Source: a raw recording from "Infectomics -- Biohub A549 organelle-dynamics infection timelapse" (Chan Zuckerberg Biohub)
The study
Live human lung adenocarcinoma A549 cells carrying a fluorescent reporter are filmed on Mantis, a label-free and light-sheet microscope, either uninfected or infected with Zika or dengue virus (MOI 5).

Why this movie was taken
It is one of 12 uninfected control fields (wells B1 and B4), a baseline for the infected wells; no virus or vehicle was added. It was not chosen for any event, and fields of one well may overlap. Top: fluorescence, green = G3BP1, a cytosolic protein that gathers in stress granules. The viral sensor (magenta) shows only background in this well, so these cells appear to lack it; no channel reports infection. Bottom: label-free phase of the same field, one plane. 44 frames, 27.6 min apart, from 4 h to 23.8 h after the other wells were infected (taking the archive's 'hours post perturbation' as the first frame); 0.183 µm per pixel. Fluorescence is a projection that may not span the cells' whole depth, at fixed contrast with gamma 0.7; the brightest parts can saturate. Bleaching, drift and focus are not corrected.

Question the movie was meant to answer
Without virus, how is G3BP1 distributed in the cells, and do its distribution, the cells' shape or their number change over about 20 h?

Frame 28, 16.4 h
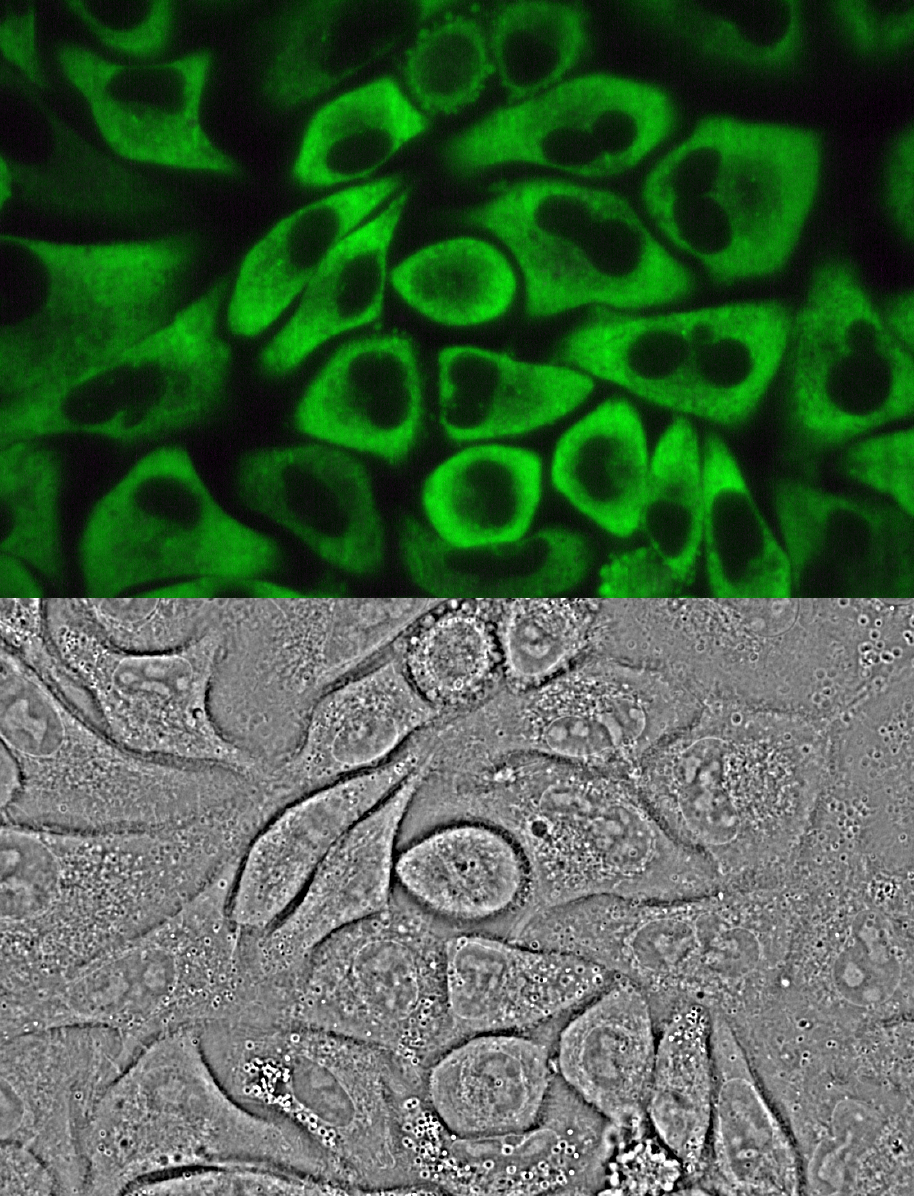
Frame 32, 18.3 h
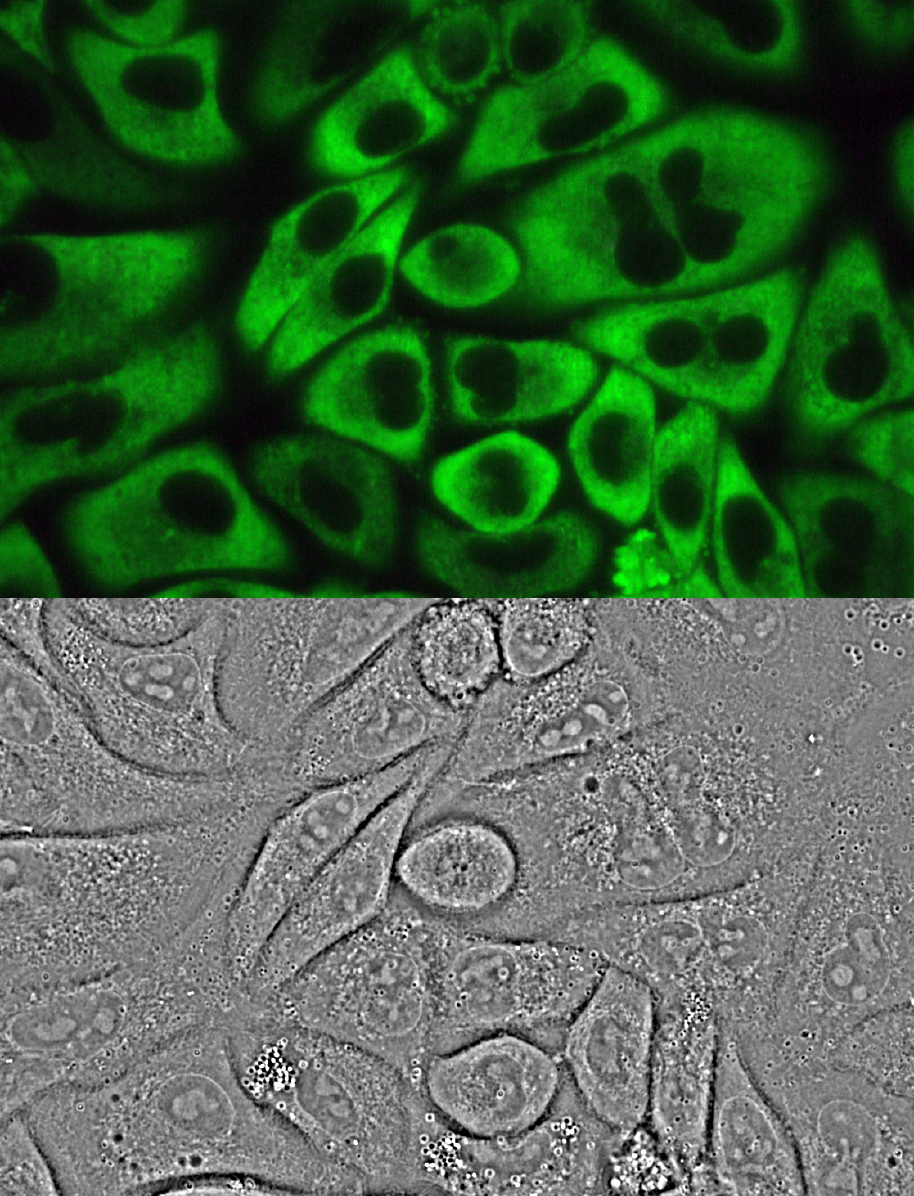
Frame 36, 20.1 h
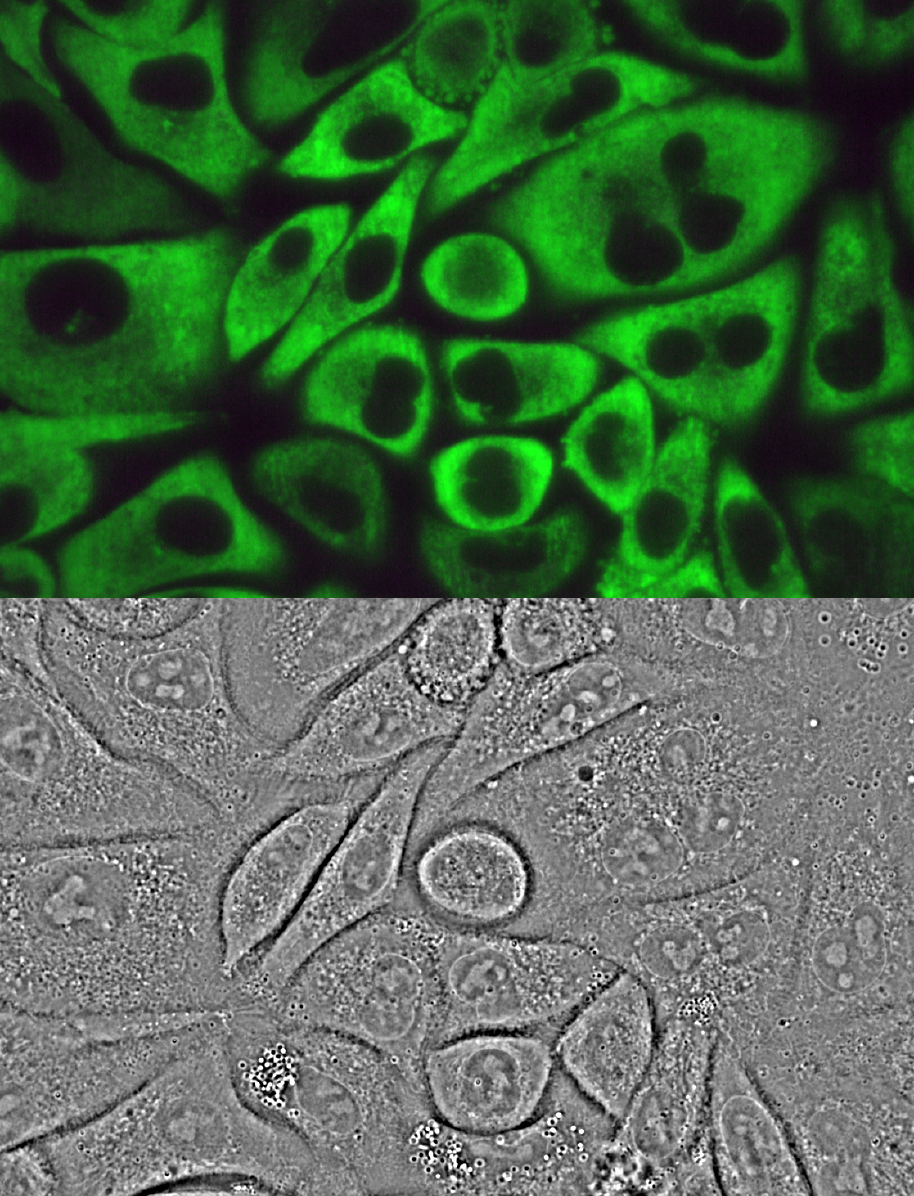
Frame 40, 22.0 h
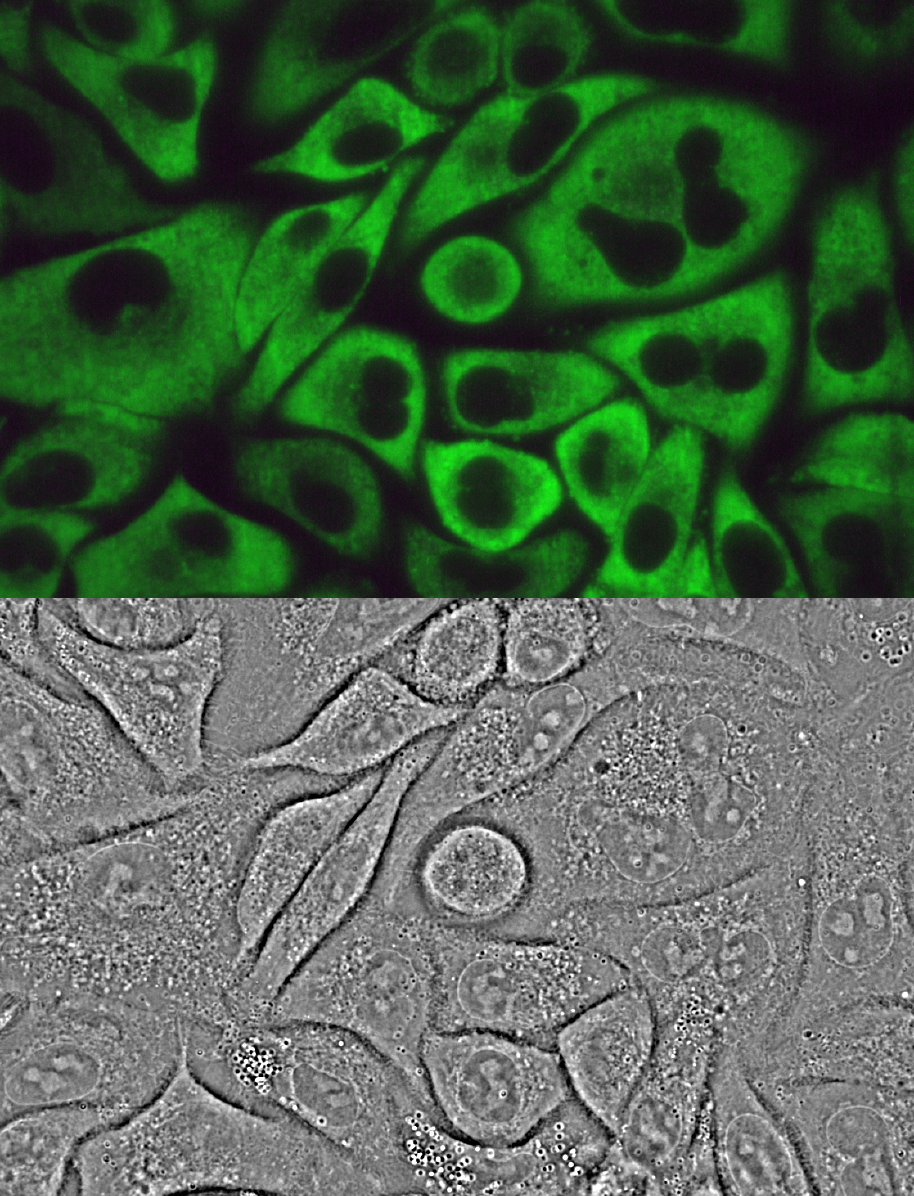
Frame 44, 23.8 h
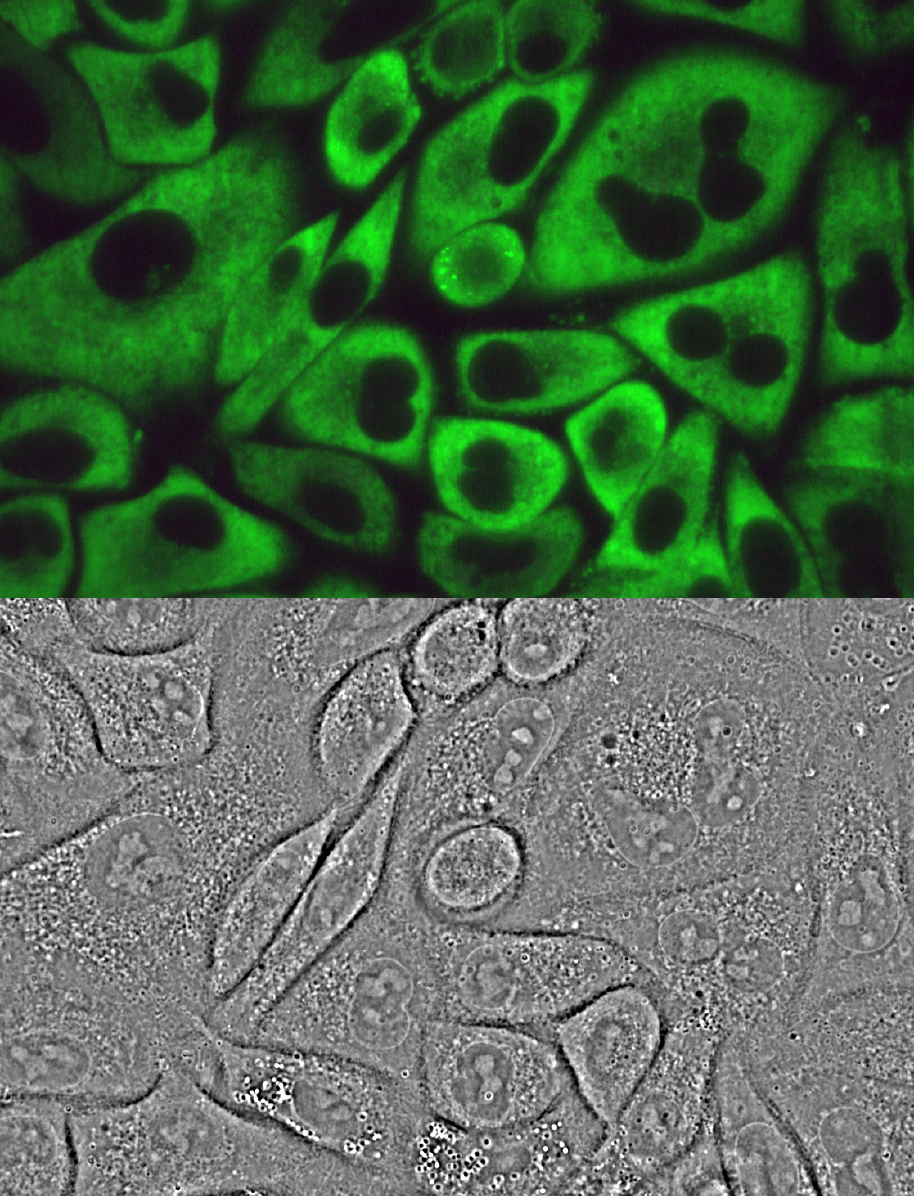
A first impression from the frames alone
G3BP1 condenses into puncta only in this poorly attached cell as it shrinks. Seen: diffuse G3BP1 at 22.9 h, few small puncta at 23.3 h, brighter and more numerous puncta clustered on one side of the cytoplasm by 23.8 h, with a smaller outline. Neighbours in the same medium stay diffuse. Known: translational arrest and crowding favour G3BP1 condensation. Inferred: stress granules triggered by a cell-autonomous crisis such as volume loss, prolonged loss of anchorage or early death. This matters for infected wells because it gives a virus-free source of puncta.

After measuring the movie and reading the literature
One rounded, uninfected cell suddenly shows G3BP1 spots
In one of five uninfected movies, one rounded lung cancer cell gathered the protein G3BP1 into bright spots about three hours after drawing in its only visible extension, while four other round cells we checked stayed without such spots; the cause was not tested.

What could not be tested comes first. No marker of stress granules, translation, death, volume or adhesion is available, so what the spots are and why they formed remain inference.

What is seen is one cell. G3BP1 is normally spread through the cytoplasm. At 22.9 h this cell was smooth; at 23.3 h it held four spots and at 23.8 h eight detections, five of them substantial, some saturated and over 1 um wide. They lie inside the cytoplasm on two sides, with no partner in red or phase.

Its history corrects the first reader. It was roughly round in frames 1-17, then pointed, and lost the point between 19.7 and 20.1 h. Spots came 3.2 h later, as the projected outline fell 10% over two frames and neighbours closed in. The outline must be read with care. From frame 35 to 42 the cell's total signal fell 34% while the field barely changed, so it probably shifted relative to the projected depth. At frame 44 the whole field was also about 8% brighter and 7% sharper. Depth or focus could have exaggerated the growth of the spots. It is less likely to have created them, since at frame 43 the field hardly changed.

Specificity is limited. One of five uninfected movies held such a cell. The same detector found many puncta in the one Zika movie, but its cluster score did not by number separate our cell (4) from control texture (up to 6); the eye did. Of five round or rounded cells examined closely, one had puncta. The other four, in this field and two other control fields, did not, nor did this cell during its earlier round period. Rounding is therefore not sufficient, which weakens 'poor attachment' as the cause.

The best reading is stress-granule-like condensation from a stress within the cell, about 60%, with loss of adhesion as the trigger at about 25%. The nearest paper opened, a preprint (PMC13648863), already shows that detachment and FAK inhibition induce G3BP1 granules. What is left is a single spontaneous example, delayed after an extension was lost. Early death, crowding, and other G3BP1 bodies remain open; the movie ends half an hour after onset. A paracrine signal (compare PMC8976915) or stray virus is unlikely but not excluded.

The record reports nothing of this and no source paper was found. The practical point is narrow: at least one uninfected cell had G3BP1 puncta, so scoring in infected wells should record rounding. TIA1 and poly(A) RNA labelling, cycloheximide, volume and caspase reporters, full-depth stacks and filming past 24 h would decide.

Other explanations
The first three concern the trigger and can overlap the best explanation, so percentages do not sum to 100.
1) Early death or energy failure, about 20%. For: outline falls in a chronically rounded cell. Against: smooth outline, no fragmentation in phase to the last frame. Fate unknown; untested.
2) Volume loss or crowding, about 15%. For: outline -10%, field-normalised mean +13% at onset. Against: the larger outline drop at frames 35-36 (-13%) gave no spots; mean signal was higher in frames 1-3 (about 0.61) with none, though bleaching spoils that comparison; projected outline is not volume.
3) Stray virus or a paracrine signal, about 3%. For: puncta also occur in the Zika movie. Against: 1 cell in a well with no virus added. No infection reporter, so not excluded.
4) Other G3BP1-containing bodies, not stress granules (aggregates, P-body-like, lysosomal), about 20%. No co-marker; no red or phase counterpart.
5) Projection, focus, debris or display artefact, about 4%. The cell may have changed depth, and at frame 44 the field was about 8% brighter and 7% sharper, which could exaggerate the growth or bring existing spots into view. Against: the first spots appear at frame 43, when field median (+1%) and sharpness (+4%) hardly changed; they persist, and nothing as bright was seen in 42 earlier frames at varied cell positions.
6) Mitotic entry, about 2%. Against: the dim central zone persists.

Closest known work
PMC13648863 (preprint, opened at search terms) is nearest: EDTA detachment rapidly induces EGFP-G3BP1 granules in live U2OS G3BP1/2-knockout cells, granules form during early re-adhesion, and FAK inhibition induces them; pathway RhoA-ROCK-PERK-eIF2alpha. Same: G3BP1 granules with impaired attachment and no virus. Differs: imposed there, spontaneous and about 3 h after losing an extension in one A549 cell here; attachment unmeasured here. Left as new: only this single spontaneous case and its order of events.
PMC8976915 (opened at search terms): virus-free supernatant from infected cells induces G3BP1 granules in bystanders. Differs: needs infected cells.
PMC7948973 (abstract opening only): review of hyperosmotic condensation. No osmotic change is recorded here.
PMC6613768, PMC5225315 (abstract openings only): flaviviruses and stress granules; context only.

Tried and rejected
An Otsu outline merged the cell with neighbours and lost it in several frames; replaced by a radial edge fit checked by eye for frames 33-44 and run without an overlay for frames 1-32. One script gave no output. Two loose detectors were dominated by texture.
Strict cluster rule (at least 4 spots within 50 px; frames flagged): main 3, other controls 0, 9, 1 and 2, Zika 23. It does not separate this cell by number: the cell scored 4 spots, control texture up to 6, Zika up to 14. The cell was told apart by eye from texture, blebs and edges. The rule keeps only the densest cluster per frame, missed this cell at frame 43 and would miss cells with few spots, so absence in controls is not proven.
The looser in-cell threshold flagged 4 and 8 small hits in frames 33-34, maximum relative contrast 0.67 (share under 0.001), mostly gone with the absolute threshold. A second cell that rounded up here in frames 42-44 had no comparable cluster, only one faint spot. Neighbours were judged by eye, not scored singly. Dengue was not opened.

